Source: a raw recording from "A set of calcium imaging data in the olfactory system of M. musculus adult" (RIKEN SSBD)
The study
In vivo two-photon GCaMP imaging of sensory neurons, their axon terminals in glomeruli, and mitral/tufted cells, comparing activity during nasal airflow and during odors at several dilutions.

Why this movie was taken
It is one trial of a concentration series that includes blank (no odor) trials and mixtures labelled with benzaldehyde or valeraldehyde at different dilutions. The label 'Varmix8100' is read as a mixture containing valeraldehyde, 1:8100; proportions are unknown. The mouse is tracheotomized, with artificial sniffing, one cycle per 0.6 s (inferred). GCaMP3 (brighter when calcium rises) is in mitral/tufted cells, inferred to be dendrites in glomeruli; no structure is labelled. Both panels show the same 509 x 24 µm strip, about 0.66 µm per displayed pixel. Top: fluorescence, gray, lightly smoothed. Bottom: dF/F against the mean of 48-53 s, 4 µm blur: black no change, red +30%, yellow +80%, white +150% or more, blue -25%, cyan -50%. 207 frames, 0.106 s apart, each the mean of 3 scans, cover 48.0 to 69.8 s of a 73 s recording. Odor onset is not recorded; about 55 s is inferred from sampled trials of the series. No sniff trace, motion or bleaching correction; detector offset is not subtracted.

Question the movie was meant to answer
Does fluorescence in this strip change around the presumed odor time at this dilution, and if so where, when and in which direction?

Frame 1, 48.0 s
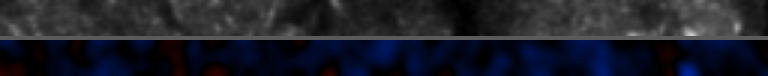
Mitral and tufted cells, the output neurons of the olfactory bulb, carry GCaMP3 here, and the textured neuropil is probably their dendritic tufts inside several neighbouring glomeruli. The darker gaps between patches could be glomerular borders or blood vessels. From other work, each glomerulus collects axons from sensory neurons sharing one odorant receptor. Their glutamate depolarizes the tufts, calcium enters through voltage-gated channels and NMDA receptors, and GCaMP3 brightens. Periglomerular and other local interneurons restrain this drive, so an odor can excite one glomerulus while suppressing its neighbour.

Because the mouse breathes through a tracheotomy, artificial sniffing sets nasal airflow independently of breathing. Airflow alone can activate some sensory neurons mechanically, so the tufts may already follow a 0.6 s rhythm before odor. The trial asks whether a dilute mixture, presumably arriving near 55 s, adds to or subtracts from that activity.

For now the tufts sit near their resting calcium level: most of the strip is slightly below its baseline mean, with a few small patches slightly above. This moment belongs to the baseline window itself, so such shallow deviations are expected; a low point of the sniff cycle or photon noise could explain them, and one frame cannot separate these.

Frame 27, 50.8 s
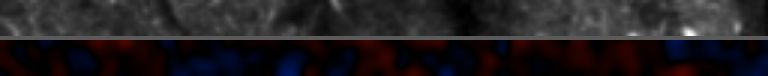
The tufts remain in their pre-odor resting state, but their calcium already pulses with what is probably the artificial sniff. All the patches rise and fall nearly together by about 4-6% every 0.6 s, with highs near 48.2, 48.8, 49.4, 50.0 and 50.6 s and lows about halfway between, and no glomerulus holds a rise or a dip.

A drive shared by many glomeruli would do this. Airflow-evoked sensory input is the best candidate: in other work, airflow-evoked spiking of sensory neurons helps set the basal activity of glomeruli (PMC13116878). The swings are small, as expected if slow GCaMP3 blurs each pulse into the next. The tissue does not shift sideways with them, but small movement in depth or vascular pulsation could also change the whole strip at once, and there is no sniff trace to decide.

So regular a rhythm is not photon noise, and it makes the opening dip an ordinary part of the baseline. An odor response should outlast one cycle or single out particular glomeruli.

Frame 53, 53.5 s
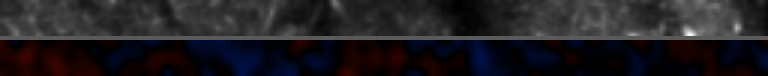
The tufts are still at rest and keep the same shared 0.6 s rhythm. Nearly the whole strip was slightly raised near 51.2, 51.8, 52.4 and 53.0 s and slightly low near 51.5, 52.1, 52.7 and 53.3 s; it is now climbing again from the last low. An unbroken rhythm at the inferred sniff period strengthens airflow-driven input as its cause. The swing is weaker in the dark gap, where little tuft signal is expected, but it does not vanish there, so pulsation, movement in depth or out-of-focus neuropil may add to it.

During the high near 52.4-52.6 s, the roughly 100 µm, glomerulus-sized patch beside the gap reached about +10%, two to three times the rise of its neighbours. Spontaneous or stronger sniff-evoked input to one glomerulus could do that, but the rise was gone by 52.8 s, within one cycle, so I would not call it a response. The current moment lies just outside the baseline window, and no glomerulus has departed from rest.

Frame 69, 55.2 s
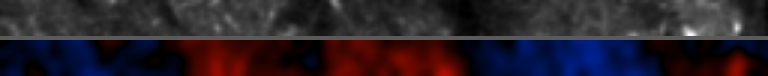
Two neighbouring glomeruli now leave the shared rhythm, which could be the first sign of an odor response. From an ordinary sniff low near 55.1 s, about 5-8% below baseline, both climbed within a single 0.1 s step to about 10% above it, roughly twice the height of the usual high and about a fifth of a second before the next one was due. The larger, about 90 µm wide, borders the dark gap; the smaller lies beyond a narrow band of tissue.

The early rise fits the inferred odor time: sensory axons of responsive glomeruli would release glutamate and bring calcium into their tufts. Across the gap, a domain just over 100 µm wide is about 8% low, and the far flank, beyond the smaller riser, is about 3% low. Neither can yet be called suppressed, because both dip about this far in ordinary sniff lows; the first of them was 7% low near 54.0 s and recovered. Only what happens on the coming sniff will show whether they are held down.

Up to 55.1 s the whole strip had kept its regular rhythm, with lows near 53.9, 54.5 and 55.1 s.

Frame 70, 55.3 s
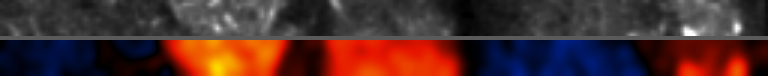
The tufts of at least two neighbouring glomeruli are now strongly excited, most likely by the first odor-laden sniff. Within a single 0.1 s step, calcium in the roughly 80 µm domain climbed from about 10% to about 40-60% above baseline, overtaking the wider riser beside the gap, which reached about 30-40%. Both brighten across their whole width and stop at sharp edges, while the narrow band between them stays near rest, as expected if each is one glomerulus with its own sensory axons. The unequal rise could reflect different receptor sensitivity or indicator level.

A third site, beyond the low domain, joins with patches near +30%, perhaps only part of its glomerulus.

So steep, bounded a rise, with tuft texture in place, exceeds the earlier shared fluctuation and makes a focus shift unlikely. In the blank trial of the same strip the strongest domain stays near rest at this time, which ties its rise here to odor; the wider one starts to rise there too, though only to about +10%, so part of its response may need no odor. The domain across the gap stays about 8% low and has not begun to climb with the others; suppression by interneurons is still a guess.

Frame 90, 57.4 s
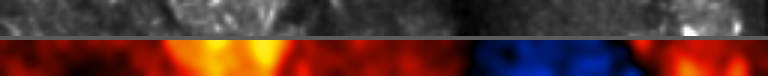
The tuft responses have lasted about 2 s and now look like a sustained odor response that each sniff renews. The roughly 80 µm glomerulus climbed to just over double its baseline by 55.9 s, then swung between about +70% and +100-105%, with highs at 55.9, 56.5 and 57.1 s. Its wider neighbour peaked near +55% and the third site, now filled out, near +58%, and both swung with it. Repeated bursts of sensory glutamate release would do this.

The domain across the gap held about 6-10% below baseline and lost its own rhythm: its sniff swing shrank from about 4% either way to about 1%, while its neighbours kept theirs. In the blank trial it also sags by about 5% but keeps most of its swing. Lateral inhibition of sniff-driven activity, through periglomerular or short-axon cells, would fit, though loss of excitatory drive could contribute.

The far flank missed the first sniff, then rose to about +20% by 56.0 s. Without odor it rises sooner, to nearly +30%, and the wider glomerulus also reaches about +30%, so switching of the airstream, or trace odor in it, probably drives part of both; the delay here may be early inhibition.

At 57.4 s the excited tufts are in a sniff trough, the wider glomerulus near +15%.

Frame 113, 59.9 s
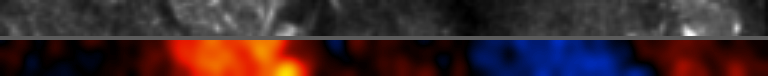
The excited tufts follow the sniff cycle while their response runs down. The strongest glomerulus peaks every 0.6 s, near 57.7, 58.3, 58.9 and 59.5 s, and each high and low is a little smaller than the last, from +92% to +77% and from about +54% to +41%. The wider glomerulus swings with it, from about +30% at 58.3 s to +8% at 58.6 s and +22% at 59.4 s, and is now near rest; the third site has faded to about +10%. The 57.4 s fall was therefore one trough in a series, not the odor ending. Receptor adaptation, presynaptic inhibition or falling odor could explain so gradual a decline.

The low domain stays about 10-12% below baseline and still shows almost no sniff swing, as expected of sustained inhibition. Tissue movement, which would act on all the domains, would not remove the rhythm from this one alone.

At the strongest glomerulus's border, a rounded body roughly 15 µm across, faintly visible before the odor, brightened steadily to about +70-80%. It lies still while doing so, which makes sideways drift unlikely; it is perhaps the cell body of an external tufted cell accumulating calcium.

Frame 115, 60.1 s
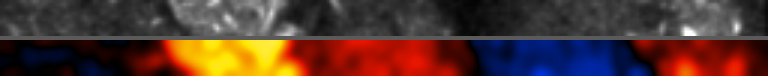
The excited glomeruli have been driven again, most likely by the next odor-laden sniff, so the deep trough at 59.9 s did not mark the odor's end. Tuft calcium climbed together in all three within about 0.2 s: the strongest glomerulus from about +40% to +70%, its wider neighbour from near rest to about +23%, and the third site from +10% to about +20%, more in small patches. Near-synchronous sensory glutamate release would do this. The strongest remains below its early peak at double baseline and a little below its previous high, so a slow rundown still looks likely.

The low domain stays about 11% below baseline and does not join the rise, and the far flank stays near rest. This selectivity, with tuft texture in place, argues against focus shift or pulsation. Because the low domain did pulse with each sniff before the odor, its drive has probably been blocked or withdrawn rather than being absent all along.

The border spot stays near +70-75% and shows no clear share in the pulse, so it probably follows its own calcium source.

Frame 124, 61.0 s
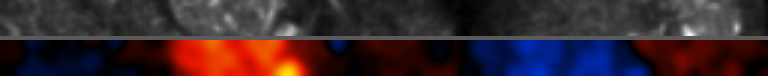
The excited tufts go through one full sniff-locked cycle of the rhythm they have kept since the odor began. Calcium in the strongest glomerulus falls from about +74% at 60.2 s to +42% by 60.4-60.5 s, climbs back to about +70% at 60.7 s, then drops to about +34% by 61.0 s. Its wider neighbour and the third site peak with it, about 0.6 s apart. Each inhalation probably triggers a burst of sensory glutamate release, and calcium clearance dominates between bursts. The wider glomerulus returns almost to rest each time, while the strongest keeps a raised floor, perhaps from stronger or longer-lasting input.

Both the peak and the floor are slightly lower than in the cycle before, so the slow rundown continues, but the odor probably still reached the epithelium at 60.7 s.

The low domain holds at about 10-12% below baseline with almost no rhythm, which also argues against airflow-linked movement. The border spot stays near +70% through both troughs, so it is not simply following the tufts.

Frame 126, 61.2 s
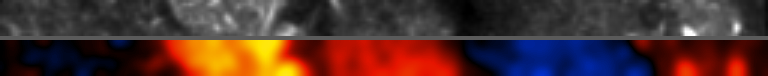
The next odor-laden sniff has probably arrived, continuing the 0.6 s rhythm. Tuft calcium in the wider glomerulus begins rising by 61.1 s, to about +10%, and reaches about +25% by 61.2 s. The strongest glomerulus barely moves in the first step, from about +34% to +40%, then climbs to about +60%. The later step is steeper, as expected if glutamate release from many sensory axons builds over a fraction of a sniff. The wider glomerulus matches its last two highs, but the strongest is about 10% below its own, so its rundown goes on while the neighbour's input holds.

The third site rises unevenly, to about +30% in two small spots that lie near its brightest structures, possibly tufted cell bodies or thick dendrites, while the tissue between them rises less.

The low domain stays about 11% below baseline through another upstroke, so its inhibition, if that is the cause, outlasts single sniffs. The border spot again holds near +75%, showing no clear share in this pulse.

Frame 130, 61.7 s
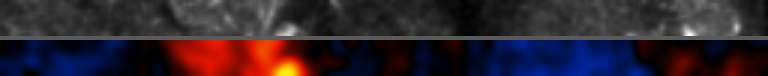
The excited tufts finish another sniff-locked pulse and fall together, probably as glutamate release ebbs after the inhalation and calcium is pumped out. The strongest glomerulus peaks near +60% at 61.3 s, about 0.6 s after its previous high of about +70%, then drops to about +25% by 61.7 s. Its wider neighbour slides from about +25% to rest, and the third site's two spots fade from about +30% to +10%.

The strongest glomerulus is now below its floors in the last two troughs, +42% and +34%, and is still falling. Input between sniffs may be weakening, or the odor may be ending; the next upstroke, due about now, should help tell.

The far flank also slips to about -5%, as in an ordinary sniff low. The low domain stays about 10% below baseline without dipping further, and the border spot remains near +75%, still uncoupled from the tufts' fall.

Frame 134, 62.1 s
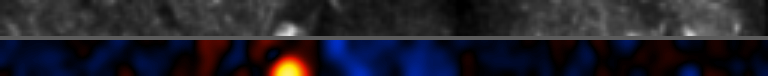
The excited glomeruli have missed their next sniff-locked pulse, so odor drive has probably ended or fallen below threshold. An upstroke was due near 61.9 s, but tuft calcium in the strongest glomerulus kept sliding from about +25% to near rest by 62.1 s, and the third site returned to rest. Such smooth decline fits calcium clearance and GCaMP3 decay without fresh glutamate release.

The low domain, about 10% down for nearly seven seconds, rose to near rest mainly between 61.9 and 62.0 s, about when its sniff high was due. It has probably regained the sniff-driven activity it lost during the odor, which would also mean that the sniff itself still came. Release from inhibition would do this, but in the blank trial this domain shows a similar upswing at 62.0 s, so the step alone does not prove it.

The wider glomerulus instead undershot to about -10%. It does so in the blank trial too, so the end of an airstream change is likelier than an odor-specific inhibition.

The border spot brightened faster, from about +75% to +95%, as the tufts emptied, further evidence that it is uncoupled from them.

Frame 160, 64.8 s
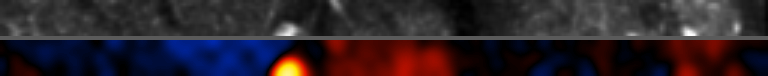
The glomeruli have left the odor-response pattern, and their roles have partly reversed. Tufts in the formerly strongest glomerulus slip below baseline by 62.2 s and stay about 10% low, with about half their pre-odor sniff swing. The wider neighbour undershoots to about -12% at 62.3 s, then pulses every 0.6 s, with highs from about +13% at 62.5 s to +23% at 63.1 and 63.8 s and +20% at 64.3 s, and lows near rest.

The sniff rhythm is the one present before odor, but the wider glomerulus now swings well beyond its pre-odor 6% either way. After the blank trial it swings only about 5% and sits below baseline, so this looks like a post-odor increase in its response to airflow rather than airflow alone. Release from inhibition or lingering odor at sensitive receptors could cause it. The strongest may be held down by adapted sensory axons or lasting inhibition; slow bleaching could contribute.

The formerly suppressed domain again pulses by about 4% around rest, confirming its release. The third site pulses weakly, to about +10-15%.

The border spot peaks at about +115-120% near 63 s and stays near +100%. It has not moved, so slow calcium in one cell is likelier than sideways drift.

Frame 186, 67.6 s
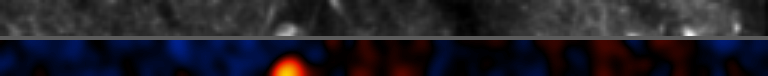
The glomeruli are back to ongoing activity with no sign of the odor pattern returning, and the wider glomerulus is still pulsing with every sniff. Its tufts peak near +20% about every 0.6 s, near 64.9, 65.6, 66.2, 66.7 and 67.4 s, and fall almost to rest between, including now at 67.6 s. This swing remains about half again as large as before the odor and about twice that in the blank trial at the same time, so whatever raised its response to airflow has lasted for over five seconds.

The other domains share the rhythm more weakly: the formerly suppressed domain reaches about +9% near 66.2 s, slightly later in each cycle than the wider glomerulus, and the formerly strongest comes up to just below rest. The strongest still sits about 5-6% low on average, but its swing is growing back toward its pre-odor size, as expected if adaptation or inhibition is wearing off; slow bleaching could still lower its mean.

The border spot fades gradually from near +100% to about +60%, brighter at its centre. Slow calcium clearance in a cell body would do this.

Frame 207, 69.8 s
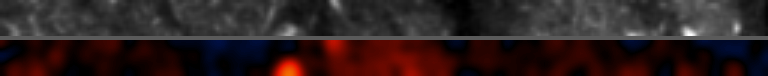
The wider glomerulus keeps pulsing without the odor pattern, so airflow probably drives its tufts, with the raised post-odor response not yet gone. Calcium there peaks near +16% at 67.9 s, +19% at 68.5 s, +14% at 69.2 s and +14% at 69.7 s, with lows near rest between, one pulse every 0.6 s. In the blank trial this glomerulus is about 5-10% below baseline at the same time and swings half as much.

The far flank rises and falls in step by about 4%, so shared airflow input or slight tissue movement contributes, but the sharp-edged, larger swing in the wider glomerulus suggests stronger drive of its own. The formerly strongest glomerulus swings from about 8% low to near rest, almost its pre-odor range, which points to recovery from adaptation or inhibition. It sits about as low in the blank trial, so its small remaining deficit may be bleaching or a slow baseline change. The formerly suppressed domain pulses slightly above rest.

The border spot continues its smooth fade, to about +45-50%, without following the pulses, as expected of slow calcium clearance in one cell.

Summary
Mitral and tufted cells receive glutamate from sensory axons in glomeruli, while local interneurons can restrain them; GCaMP3 reports the resulting calcium in what are probably their tufts. From 48 to 55.1 s the whole strip pulsed together by about 4-6% every 0.6 s, the inferred sniff period. From 55.2 s two neighbouring glomerulus-sized domains and then a third site brightened. The strongest passed double its baseline at 55.9 s, the wider neighbour reached about +55%, and both kept pulsing with each sniff until 61.3 s while the strongest's highs ran down to about +60%. A domain across the dark gap stayed 6-12% low for nearly seven seconds and almost lost its sniff swing. The pulse due near 61.9 s failed; by 62.1 s excitation had collapsed and the low domain was near rest and soon pulsing again. Afterwards the strongest sat 5-10% low, while the wider one pulsed to about +20%, more strongly than before the odor.

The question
Yes: tuft fluorescence changes around the presumed odor time, in both directions and by domain. Two domains rise from 55.2 s, a third site clearly from 55.3 s, and they remain responsive until about 61.7 s; the domain between the second and third risers is low over the same period. At 62.1 s the pattern is gone. The blank trial of the same strip helps with cause: there the strongest domain stays near rest and the third site reaches only about +10%, so their large rises need odor. The wider domain reaches about +30% and the far flank nearly +30% without odor, so an airstream change or trace odor explains part or all of those rises. The low domain also sags by about 5% in the blank but keeps most of its sniff swing; the loss of that swing is what sets this trial apart. Odor onset is unrecorded, and this is one trial against one blank.

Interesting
1. The suppressed domain's sniff swing fell from about 4% to 1% during the odor and returned afterwards. In the trials labelled 1:900 and 1:100 the same domain is instead excited, to about +50% and over +100% at its highs. Suppression at low and excitation at high concentration is known in some mitral/tufted glomeruli, and fits a balance of sensory input against inhibition (PMC11908152). Moderate confidence; imaging its sensory terminals and locally blocking GABA receptors would test this.

2. The wider glomerulus pulsed about one and a half times as strongly after the odor as before it, and about twice as strongly as after the blank, while the strongest briefly lost half its swing. Release from inhibition, lingering odor or adaptation could each contribute. Low to moderate confidence; repeated trials with a sniff trace, and airflow stopped, would help.

3. A rounded, roughly 15 µm body at the strongest glomerulus's border brightened steadily from about 57.5 s, faster again at 61.7-62.3 s, reached about +115-120% near 63 s, then faded to about +45-50%. It brightens in the same place and at similar times in the other odor trials examined, but only to about +20% in the blank, so drift is unlikely and slow calcium in one cell, perhaps an external tufted cell, is favoured. In other work, odor-responsive juxtaglomerular neurons lie close to the glomerular border and some respond at odor offset (PMC3578271). Moderate confidence; a calcium-insensitive marker and different odor durations would decide.

